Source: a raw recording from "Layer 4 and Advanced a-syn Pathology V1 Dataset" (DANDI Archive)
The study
Alpha-synuclein preformed fibrils, which seed Lewy-like aggregates, were injected into mouse primary visual cortex (V1). Neuronal calcium was then imaged there in vivo, in layer 4 at 3-6 months after injection and, in other mice, at a more advanced stage.

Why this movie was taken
It is one of many recordings made to follow V1 activity; it was not chosen for what it shows and may be uneventful. It is a spontaneous run, not a visual stimulation run, in a live Scnn1a-Cre:GCaMP8s mouse 4 months after injection. The file does not say whether this mouse got fibrils or was a control. GCaMP8s, targeted mainly to layer 4 excitatory neurons, brightens when they fire; it does not label aggregates. Left: two-photon fluorescence, fixed contrast. Right: same field, dF/F above each pixel's 30th percentile in this clip, black 0% to white +109%; fine speckle is noise, embossed edges are tissue motion. The clip is 600 of 3000 raw frames (10 Hz), averaged in fours: 150 frames, 0.4 s apart, 0-59.6 s from clip start. Averaging blurs fast events. Frames were rigidly aligned and smoothed; bleaching was not corrected. Scale is not recorded; orientation may be rotated or mirrored.

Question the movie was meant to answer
Without a presented visual stimulus, which cells in the field change in calcium signal, when, how often, and do any change together?

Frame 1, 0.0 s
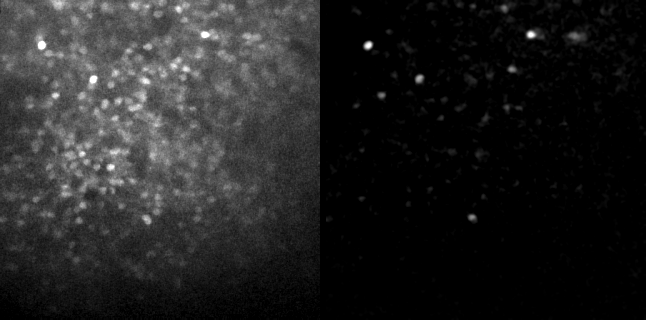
The field holds the cell bodies of mostly layer 4 excitatory neurons in mouse V1, the main cortical targets of visual thalamic input, which also excite one another and are restrained by local inhibitory cells. When such a neuron spikes, voltage-gated channels admit calcium, GCaMP8s binds it and brightens, and the signal decays as calcium is pumped out. With no stimulus presented, firing should reflect ongoing thalamic and cortical drive and the animal's arousal. In this study, alpha-synuclein aggregates could shift that activity, but this mouse's treatment is unknown and aggregates are unlabelled, so the run can only show which cells are active, when, and whether together.

The network is in a sparse state now: among scores of visible somata, about six compact cells stand clearly above their own baselines, two most strongly. They are scattered among quiet neighbours, so there is no sign of a population-wide burst. A broader, weaker patch beside one of the strongest cells is probably neuropil or out-of-focus cells. Some bright somata show almost no dF/F, so their brightness probably reflects indicator level or resting calcium rather than a current rise. One frame cannot tell whether the active cells have just fired or are decaying from earlier spikes.

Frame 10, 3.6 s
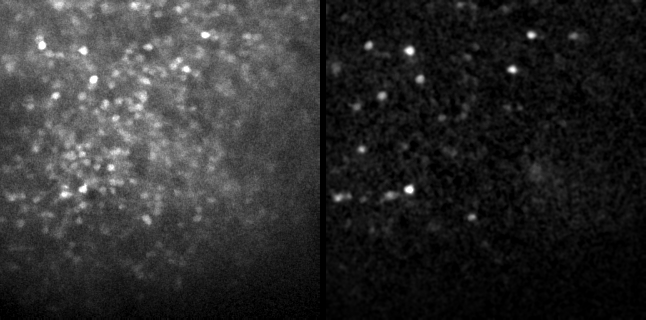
Spontaneous firing shifts here from isolated cells to a small, loosely grouped set. One soma among the lower cluster peaks near 1.2 s and is almost back to baseline by 2.4 s, as expected for a brief burst followed by calcium clearance. Between 1.6 and 2.4 s, at least four scattered cells rise, two of them from near baseline and still bright at 3.6 s, which suggests continued spiking. By 3.2 s, a few more cells join beside one of these, and most of those are already dimmer at 3.6 s.

The near-coincidence could reflect shared thalamic or recurrent cortical drive, or an arousal change, but one episode could be chance, and most neighbours stay quiet. The strongest cell at the far edge of the cluster mainly declines, so it was probably decaying from spikes before the clip. Another active cell dims, then rises again around 1.6 s, indicating fresh firing.

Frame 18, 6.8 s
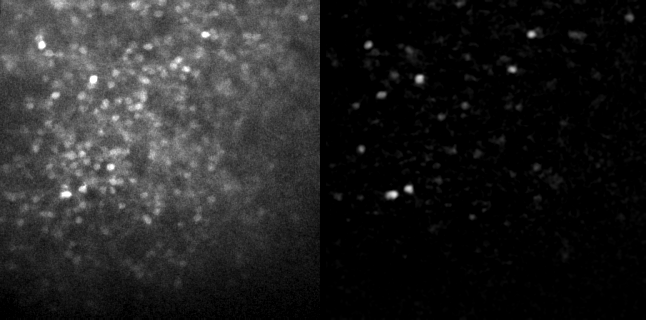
Spontaneous firing passes from one small set of neurons to another, with no population burst. In the lower cluster, one soma jumps at 4.4 s and holds near its peak until 6.4 s, so it is probably spiking continuously; only at 6.8 s does it begin to fall. Its bright neighbour was already active, so this pair overlaps in time without starting together. The strong upper cell falls to about half its peak by 4.8 s, probably because its spiking has slowed or stopped.

Around 4.8 s, two distant active cells also brighten amid a field-wide rise to about a tenth above the usual level, which may be neuropil activity from shared input or arousal. By 6.4 to 6.8 s, that diffuse signal and many cells dim together. A small focus or brightness shift could do the same, so not all of this fall need be calcium clearance. Against it, one upper soma brightens and a previously quiet cell at the far corner appears from 6.0 s, which points to fresh, cell-specific firing.

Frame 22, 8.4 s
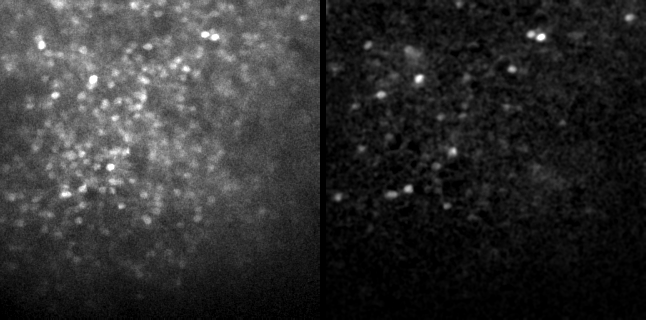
The clearest new event is the recruitment of one neuron beside an already active upper cell. It is barely above baseline at 7.2 s, jumps by 7.6 s and stays at its peak through 8.4 s, so it is probably still spiking faster than it clears calcium. Its neighbour was bright throughout, so the two overlap without starting together, like the lower pair. In that pair, the cell that rose at 4.4 s keeps decaying, while its partner sags by 7.2 s, rises again to a second peak at 8.0 s and then dims, so the partner has probably fired again on its own.

The far-corner cell brightens further, supporting the earlier reading of cell-specific firing. A diffuse signal also returns from 7.2 s, perhaps neuropil responding to shared input or arousal. At 8.4 s a central cell appears and a strong upper-left cell re-brightens, but the tissue shifts in that frame, so focus may contribute and the central cell needs later confirmation. Most neurons remain quiet.

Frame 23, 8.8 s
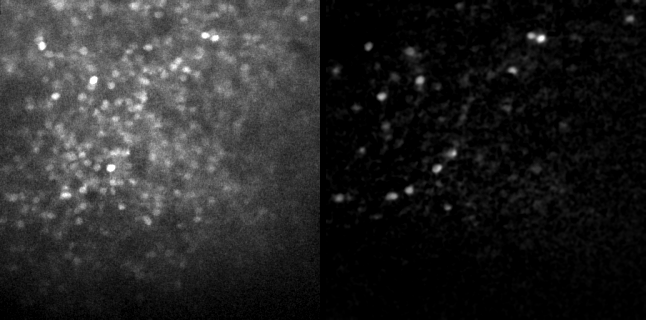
A second central neuron now joins the one that appeared at 8.4 s. It was only weakly above baseline then and brightens sharply by 8.8 s while the diffuse signal around it falls, so fresh spiking explains the rise better than a field-wide brightness change. Its neighbour stays elevated but dims slightly. Its persistence makes firing more likely than a one-frame artefact, though the tissue has shifted again and focus could still contribute. The two overlap with staggered rises, which could reflect shared input or a local excitatory connection, but one episode cannot separate these from chance.

The strong upper-left cell loses much of its 8.4 s brightening, so that was either a brief burst or partly motion. The far-corner cell also dims, as does one of the lower pair, while its partner roughly holds. The general darkening may be waning neuropil activity or a focus change, so these falls are not all clearly calcium clearance. Most neurons stay quiet.

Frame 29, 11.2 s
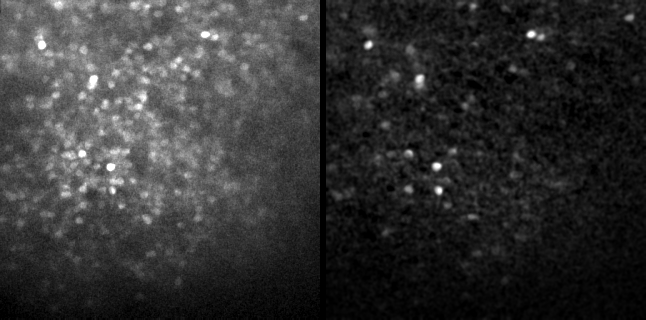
Spontaneous activity moves through several staggered neurons. The second central neuron peaks at 9.2 to 9.6 s and is still about two-thirds as bright at 11.2 s, while its neighbour fades sooner. It is therefore probably still spiking at a falling rate, and the motion caveat on its earlier rise now matters less. A mid-left cell and a small group at the left edge brighten together at 9.6 to 10.0 s, then decay, consistent with brief bursts followed by calcium clearance.

Another upper-left neuron, nearer the edge, jumps at 10.4 s, before the diffuse signal grows, which favours fresh firing. The upper-left cell that re-brightened at 8.4 s lies farther inward and climbs more gradually from 10.0 s. Just below the central pair, another neuron climbs from 10.4 to 11.2 s. In the bright upper pair, dominance switches as one cell dims while the other, which had sunk to half its peak, rises again from 10.0 s, so the two are not locked together.

The field-wide rise at 10.8 to 11.2 s may be neuropil activity or arousal, but motion could contribute, and most somata stay quiet.

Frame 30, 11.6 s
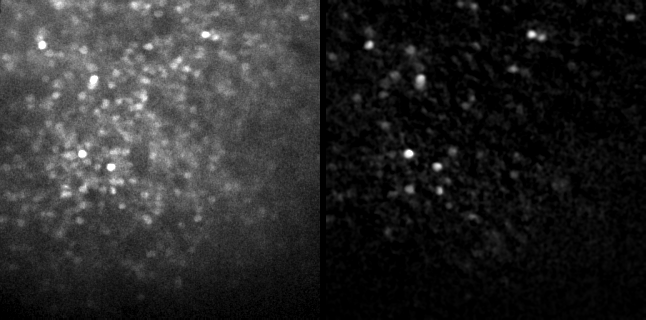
A new neuron joins the central cluster as activity around it wanes. On the left of the long-active central cell, a soma that was silent until 10.4 s and only moderately above baseline at 11.2 s becomes the brightest in this group by 11.6 s. It is not that cell's earlier partner, which lies on the opposite side and remains weak, so a further neuron has been recruited. Its rise, mostly within one 0.4 s step and against a falling background, fits a burst of spikes loading GCaMP8s with calcium better than motion or a field-wide change.

The neuron just below the central pair, which had been climbing until 11.2 s, loses over a third of its signal, so its firing has probably stopped or slowed and calcium is being cleared. The sustained central cell dims more modestly. These neighbours are therefore active in overlapping but staggered episodes, with no common onset.

The diffuse rise at 10.8 to 11.2 s has already faded, so it was brief. Waning neuropil activity or a small focus shift could explain this and contribute to the dimming. Most somata remain quiet.

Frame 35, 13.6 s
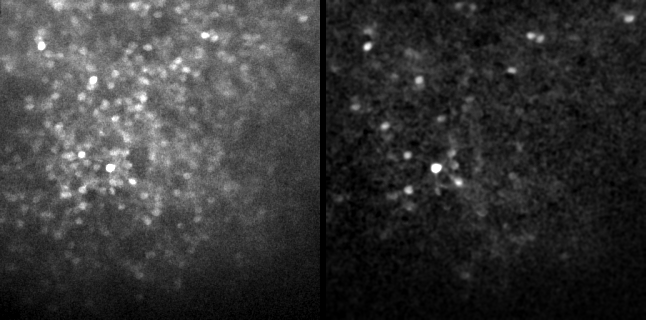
The central neurons switch from separate, decaying signals to a near-synchronous local event. The cell that fired by 11.6 s stays near its peak until 12.4 s, then falls to about half by 13.6 s, as expected once spiking slows and calcium is cleared. The long-active central cell also fades until about 12.8 s, then doubles within the last 0.4 s to become the brightest in the field. In that same step a silent neighbour just below it lights up, and two small, weaker foci beside them brighten. Faint strands nearby could be active dendrites or other neurites, but one frame cannot settle that.

This is the tightest local shared onset so far, though 0.4 s averaging hides who fired first. Shared input or local recurrent excitation could drive it, as could chance, since only three cells rise sharply. Diffuse signal jumps by about 15% too, perhaps neuropil activity or arousal, but the two strong somata far exceed it. Elsewhere, a mid-left cell rises by 12.8 s and stays elevated, and the edge cell of the upper left peaks at 12.4 to 12.8 s, while most somata remain quiet.

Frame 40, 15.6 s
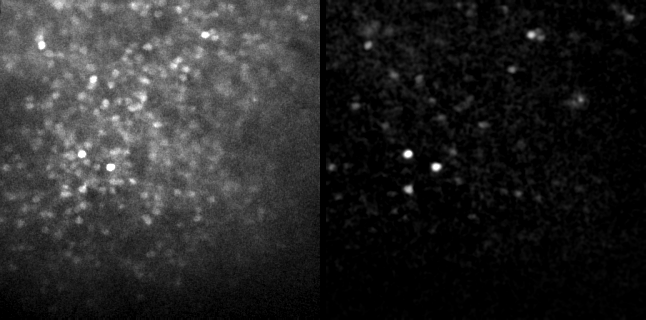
The local event in the central neurons is followed by a second, offset one. The cell just below the brightest soma peaks at 14.0 s, drops below half by 14.8 s and to about a fifth by 15.6 s, consistent with a brief burst followed by calcium clearance. The weaker foci and faint strands persist at 14.0 s and then fade over the same time, so those strands may have been active neurites. The brightest soma instead holds near its peak through 14.8 s and is only slightly dimmer by 15.6 s, suggesting continued spiking.

Two other neurons in the cluster, both already clearly active, jump together at 14.4 s. One stays very bright to 15.6 s, while the other peaks near 14.8 s and decays. Recurrent excitation could link these onsets to the 13.6 s event, but so could shared input or chance.

Elsewhere, one member of the upper pair rises at 14.8 s without its neighbour. A hazy patch with a brighter centre emerges on the far side by 15.2 s, probably neuropil or an out-of-focus cell. Diffuse signal falls sharply by 15.6 s, perhaps waning neuropil activity or a focus change; the strong somata persist through it.

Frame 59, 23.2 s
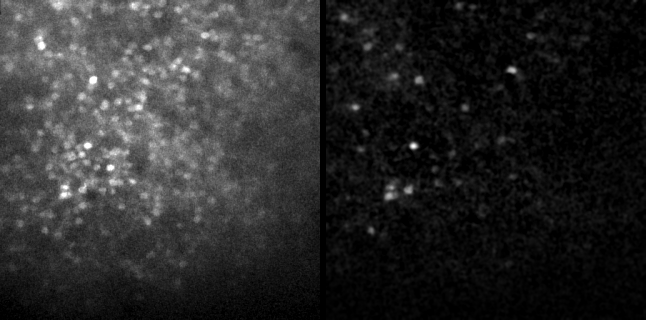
Firing passes from the two strongest central neurons to a close neighbour. The pair stay bright to 16.8 s, lose about a third by 18.0 s and are near baseline by 23.2 s, as expected once bursts end and calcium is cleared. One still looks bright in raw fluorescence with almost no dF/F, so its indicator level or resting calcium is probably high. The neighbour starts firing at 16.8 to 17.2 s, while the pair are still bright, and is the strongest cell by 19.2 s. Two more neurons, one central and one farther up, fire at 17.2 to 17.6 s. Local excitation could link these onsets, but so could shared input or chance.

At 20.8 s the whole field darkens, then recovers by 22.0 s. The neighbour's dip starts at 20.0 s, is much deeper than the field's and reverses by 21.6 s while the field is still dark, so it probably reflects a real pause in spiking.

At 22.0 s three clustered lower somata rise in the same 0.4 s step, including one active at 15.6 s. The tissue shifts in that frame, but they remain active at 23.2 s, which supports local co-activation. An upper cell and a mid-left cell also brighten by 23.2 s, while most neurons stay quiet.

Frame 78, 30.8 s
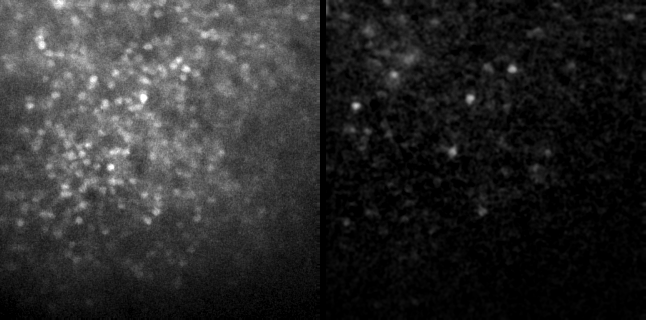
Activity leaves the lower central neurons and shifts to scattered upper and left-hand cells. The strongest central cell fades by 24.4 s and is near baseline by 25.6 s, while the three lower somata stay modestly active until about 26.4 s and are largely gone by 27.2 s, consistent with spiking ending and calcium being cleared.

Two adjacent upper-left cells are bright together at 25.6 s, one already active at 24.4 s, and another upper cell has re-brightened from 24.8 s. By 27.2 s the persistently active upper cell gains a strongly active neighbour, which dims by 28.4 s while the first remains active. These brief overlaps could reflect shared input, local excitation or chance.

The mid-left cell strengthens by 28.4 s and stays bright through a field-wide dip at 29.2 to 29.6 s, so sustained firing is likely; the dip may be reduced neuropil activity or a focus change. Another soma builds from 28.4 s to a peak at 30.4 s, by which time a further central cell, one that was active at 8.4 s, has appeared. Most neurons stay quiet.

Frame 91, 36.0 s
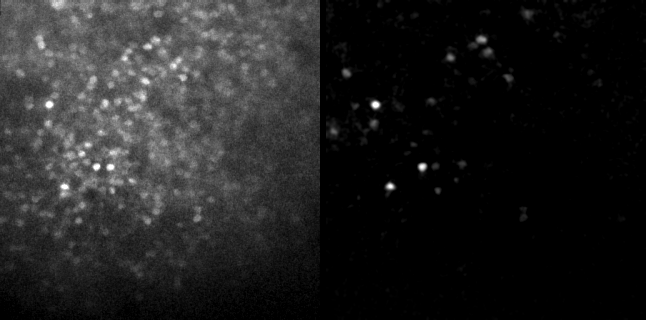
Spontaneous firing returns to the lower neurons as a relay of staggered bursts, with one wide co-activation inside it. Two cells bright at 30.8 s are weak by 31.6 s. A low neuron climbs to a peak at 32.0 s; at 32.4 s a lower central neuron fires strongly from near baseline, then fades over about 2 s, consistent with a burst and calcium clearance. As it falls, a lower-left neighbour is bright by 33.6 s, a mid-left cell by 34.0 s and a central cell by 35.2 s. These last three stay high to 36.0 s while diffuse signal drops, so continued spiking is likely. The persistently active mid-left cell fades as its neighbour takes over. Local excitation could pass activity along, but shared input or chance fits too.

At 32.4 s about nine scattered neurons, including an adjacent far-side pair, rise within 0.4 s, more than chance overlap of such traces should give. The tissue shifts then, but several decay over the next 1 to 2 s like calcium transients, so shared input or arousal is likely. A small upper group then builds from about 33.6 to 35.2 s and largely persists. Most neurons stay quiet.

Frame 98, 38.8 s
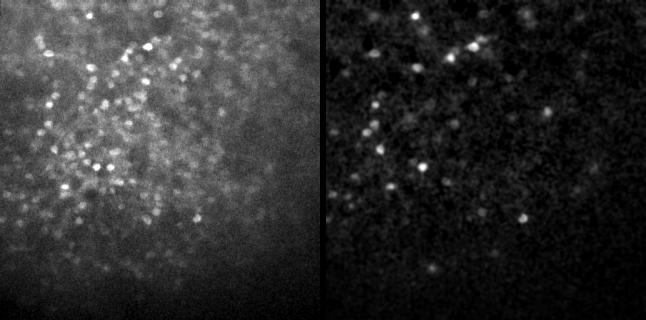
The network moves from a dip into a broader active state, and scattered neurons are recruited almost together. Diffuse signal and most active cells dim together until 36.8 s, so reduced neuropil activity or a focus change may explain part of that fall. At 37.6 s the diffuse signal returns and at least eight cells rise above their surroundings within the same 0.4 s step: a strong one near the upper edge, an upper-left one and one in the sparse far-side region from near baseline, a mid-left one, a low far-side one that keeps strengthening, two in the upper group and the central cell. The tissue hardly shifts in that step, and such a count is more than chance overlap should give, so shared input or arousal is more likely than purely local excitation, though a focus change is not excluded.

Local firing is layered on top. The two upper-group cells climb to a plateau by 38.4 s while the group's earlier leader weakens, so membership shifts. At 38.8 s a mid-left neuron jumps from near baseline, probably a fresh burst, while the strong cell above it keeps fading, consistent with calcium clearance. The central cell stays bright, suggesting continued spiking. Most somata remain quiet.

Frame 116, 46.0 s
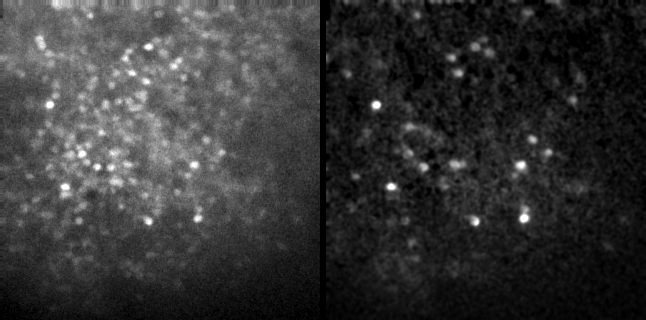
Firing moves from the upper group toward the lower and far-side neurons, with mostly staggered onsets. The mid-left neuron that jumped at 38.8 s is much weaker by 42.4 s, consistent with a burst followed by calcium clearance. The central cell declines until 41.6 s, then rises sharply by 42.4 s, so it has fired again. Its lower-left neighbour jumps from 41.2 s and remains strong to 46.0 s, suggesting continued spiking. On the far side, one cell is active from 41.2 s. By 43.6 s two adjacent neurons join it and a lower cell strengthens, a loose co-activation that could reflect shared input, local excitation or chance. One of the adjacent two has faded by 45.2 s.

The upper group stays active to about 44.4 s, then wanes. The mid-left cell near the edge jumps at 45.6 s. At 46.0 s four lower and far-side neurons rise in one step, two of them from near baseline and two already active, as diffuse signal peaks. Shared input or arousal could explain this, but the tissue shifts in that frame, so focus may contribute. A faint arc above the central cell appears at 45.6 s and is still there at 46.0 s, perhaps active neurites.

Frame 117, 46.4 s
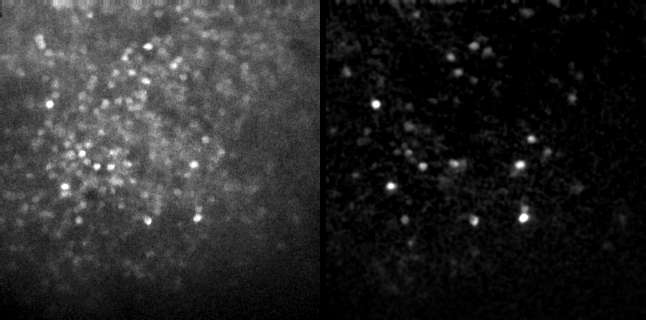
The same neurons stay active while the diffuse signal around them collapses, so this step mainly separates cell-specific firing from the brief field-wide rise at 46.0 s. The lower and far-side neurons that rose at 46.0 s all remain clearly above their surroundings, which makes a real co-activation more likely than a focus artefact. The mid-left cell near the edge, bright since 45.6 s, and the lower-left neuron also hold, consistent with continued spiking or calcium not yet cleared. The low neuron that jumped from baseline has lost about a quarter of its signal.

The faint arc above the central cell is almost gone, leaving a weak spot at one end. It lasted under a second, so brief neurite activity or motion fits. Of the two adjacent far-side neurons active at 43.6 s, one is among the brightest cells and the other stays faded, so they are not locked together. A weak low-left soma becomes slightly clearer, too small a change to call firing.

Waning neuropil activity or a further small tissue shift could explain the darkening, so small somatic dips need not be calcium clearance. Most neurons remain quiet.

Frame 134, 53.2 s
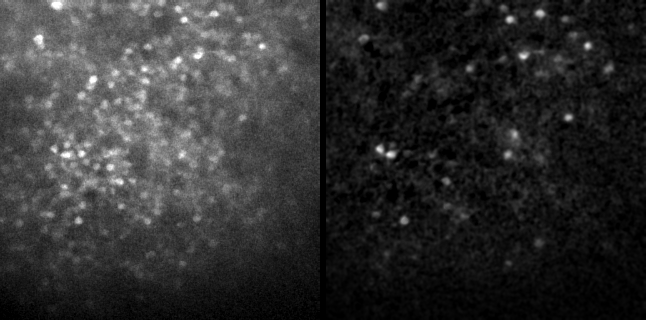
The active set turns over almost completely, moving from left-edge, lower and far-side neurons to the upper far side and a left-cluster pair. The neurons strong at 46.4 s fade over about 4 s and are weak by 50.8 s. Jumps this abrupt show how fast GCaMP8s can follow spikes, so the slow fall probably reflects tapering spiking as well as calcium clearance. Meanwhile one left-cluster cell is bright by 48.4 s and fades by 50.8 s, a separate burst. A far-side cell stays active from 48.4 s to 53.2 s through field-wide dips, so continued spiking is likely.

Upper far-side neurons build from 49.6 s. One peaks near 52.4 s, while others brighten by 53.2 s, a loose, staggered co-activation. Two adjacent left-cluster cells become strong one step apart, at 52.4 and 52.8 s; the first is the mid-left neuron that jumped at 38.8 s, firing again. Shared input, local excitation or chance could explain this. A hazy far-side patch and a nearby soma also rise.

The weak low-left soma is clearly active from 50.0 s, so it probably has fired. Diffuse signal falls and returns three times, perhaps neuropil, arousal or focus. Most neurons stay quiet.

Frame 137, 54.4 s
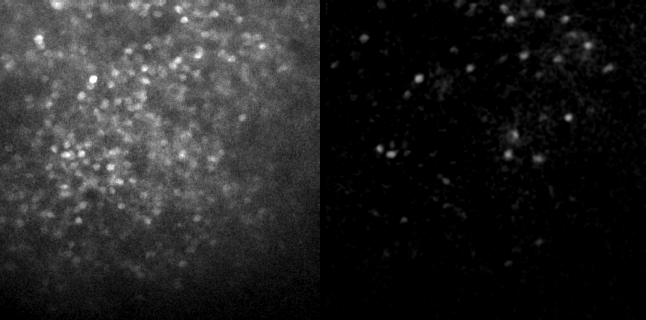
A few neurons start firing as diffuse activity wanes, so recruitment now runs against the field-wide trend. An upper-left soma, weak until 53.6 s, rises in two steps to become one of the strongest cells by 54.4 s. It is the inward upper-left neuron that was active through the first half-minute, so it has returned after about 25 s near baseline. Its climb as the background falls favours continued spiking over a focus change. A close neighbour emerges weakly at 54.0 s, too faint to show that the two are coupled. Beside the hazy far-side patch, another neuron builds more gradually to 54.4 s, while the bright soma next to the patch roughly holds. Two smaller upper far-side cells also become distinct, extending that loose, staggered co-activation.

The left-cluster pair dims one after the other, from 53.6 and 54.0 s, and the low-left soma nearly returns to baseline, consistent with spiking ending and calcium being cleared. The sharp diffuse drop means that reduced neuropil activity or a focus change may exaggerate these falls. The long-active far-side cell persists, probably still spiking, and most neurons stay quiet.

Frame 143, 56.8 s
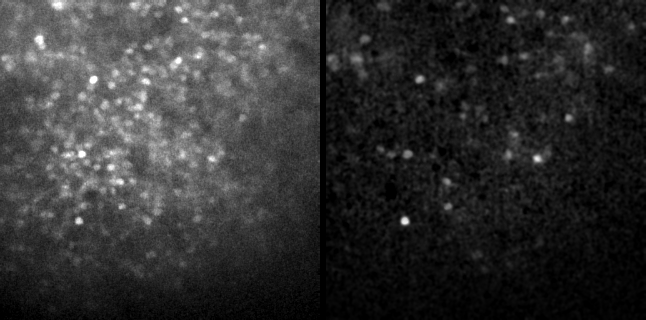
Firing passes to a new set of staggered neurons while earlier cells wane. The neuron building beside the hazy far-side patch jumps at 55.2 s and stays very bright through 56.4 s, probably spiking continuously, while the soma next to it fades from 55.6 s. Two lower central neurons brighten by 55.2 s and persist, a loose co-activation that could reflect shared input, local excitation or chance.

Near the left cluster, the earlier pair keeps fading, but a third neighbour rises from 55.6 to 56.8 s, so activity moves within the group rather than engaging it together. This third cell is the central neuron that fired strongly at 11.6 s and again from 14.4 to 17.2 s, so the same neuron is being recruited again after more than half a minute of little activity. The low-left soma, near baseline at 55.6 s, climbs in steps to become the brightest cell by 56.8 s, a second firing episode within about 7 s.

Diffuse signal surges at 56.8 s, perhaps neuropil activity or arousal, but a tissue shift in that frame may contribute. The low-left rise began before it, favouring real spiking. Most neurons stay quiet.

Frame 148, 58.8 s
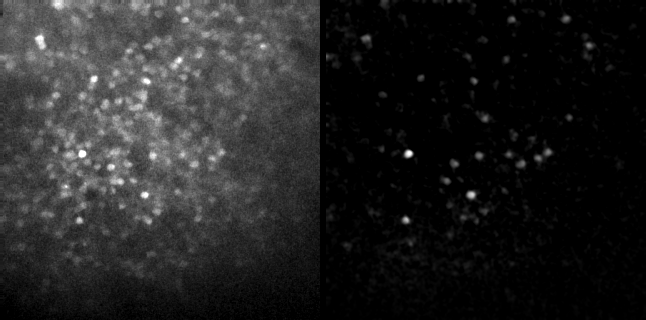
The diffuse surge from 56.8 s accompanies recruitment of a loose set of central and far-side neurons. At 57.2 s about seven cells step up together, among them an upper-central soma, at least two central cells, a close neighbour of the strong far-side neuron and the central neuron recruited again at 55.6 s. That is slightly more than chance overlap usually gives, so shared input or arousal may drive it, though local excitation, chance or motion remain possible. The diffuse signal stays up until about 58.0 s, so the 56.8 s surge was not just a one-frame shift.

Individual time courses then diverge. The re-recruited central neuron becomes the brightest cell by 57.6 s and holds, probably spiking repeatedly. The low-left soma sags, rises again at 58.0 s and only then declines, so it probably fired once more, while the strong far-side neuron falls steadily, consistent with calcium clearance. A lower central neuron, weak at 58.0 s, jumps by 58.4 s as the background fades, favouring a real burst.

By 58.8 s diffuse signal has collapsed, through waning neuropil activity or a focus change, and several somata remain above it. Most neurons stay quiet.

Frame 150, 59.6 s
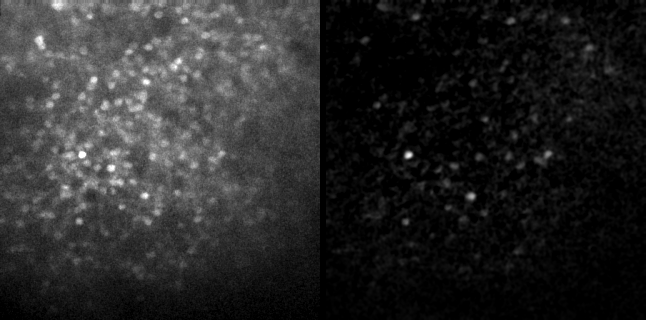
The clip ends with firing waning, and no strong new burst. The central neuron re-recruited at 55.6 s stays the brightest cell through 59.6 s, so it is probably still spiking or has calcium left to clear. The lower central neuron that jumped at 58.4 s has lost nearly half its signal, and the low-left soma fades further, consistent with calcium clearance. In the adjacent far-side pair, one cell holds while its neighbour weakens, again showing separate time courses. At 59.6 s two earlier participants, near the upper edge and at mid-left, rise weakly from baseline; the tissue shifts in that frame, so this and the faint diffuse return on the upper far side may be partly motion.

Over the minute, V1 fired sparsely. Some neurons, such as the low-left soma and the brightest final cell, fired in repeated episodes, and groups overlapped, usually with staggered onsets but with brief wider co-activations at 32.4 and 37.6 s. No population-wide burst appeared. Shared input, local excitation and chance remain unseparated for most overlaps, and nothing here can be attributed to alpha-synuclein.

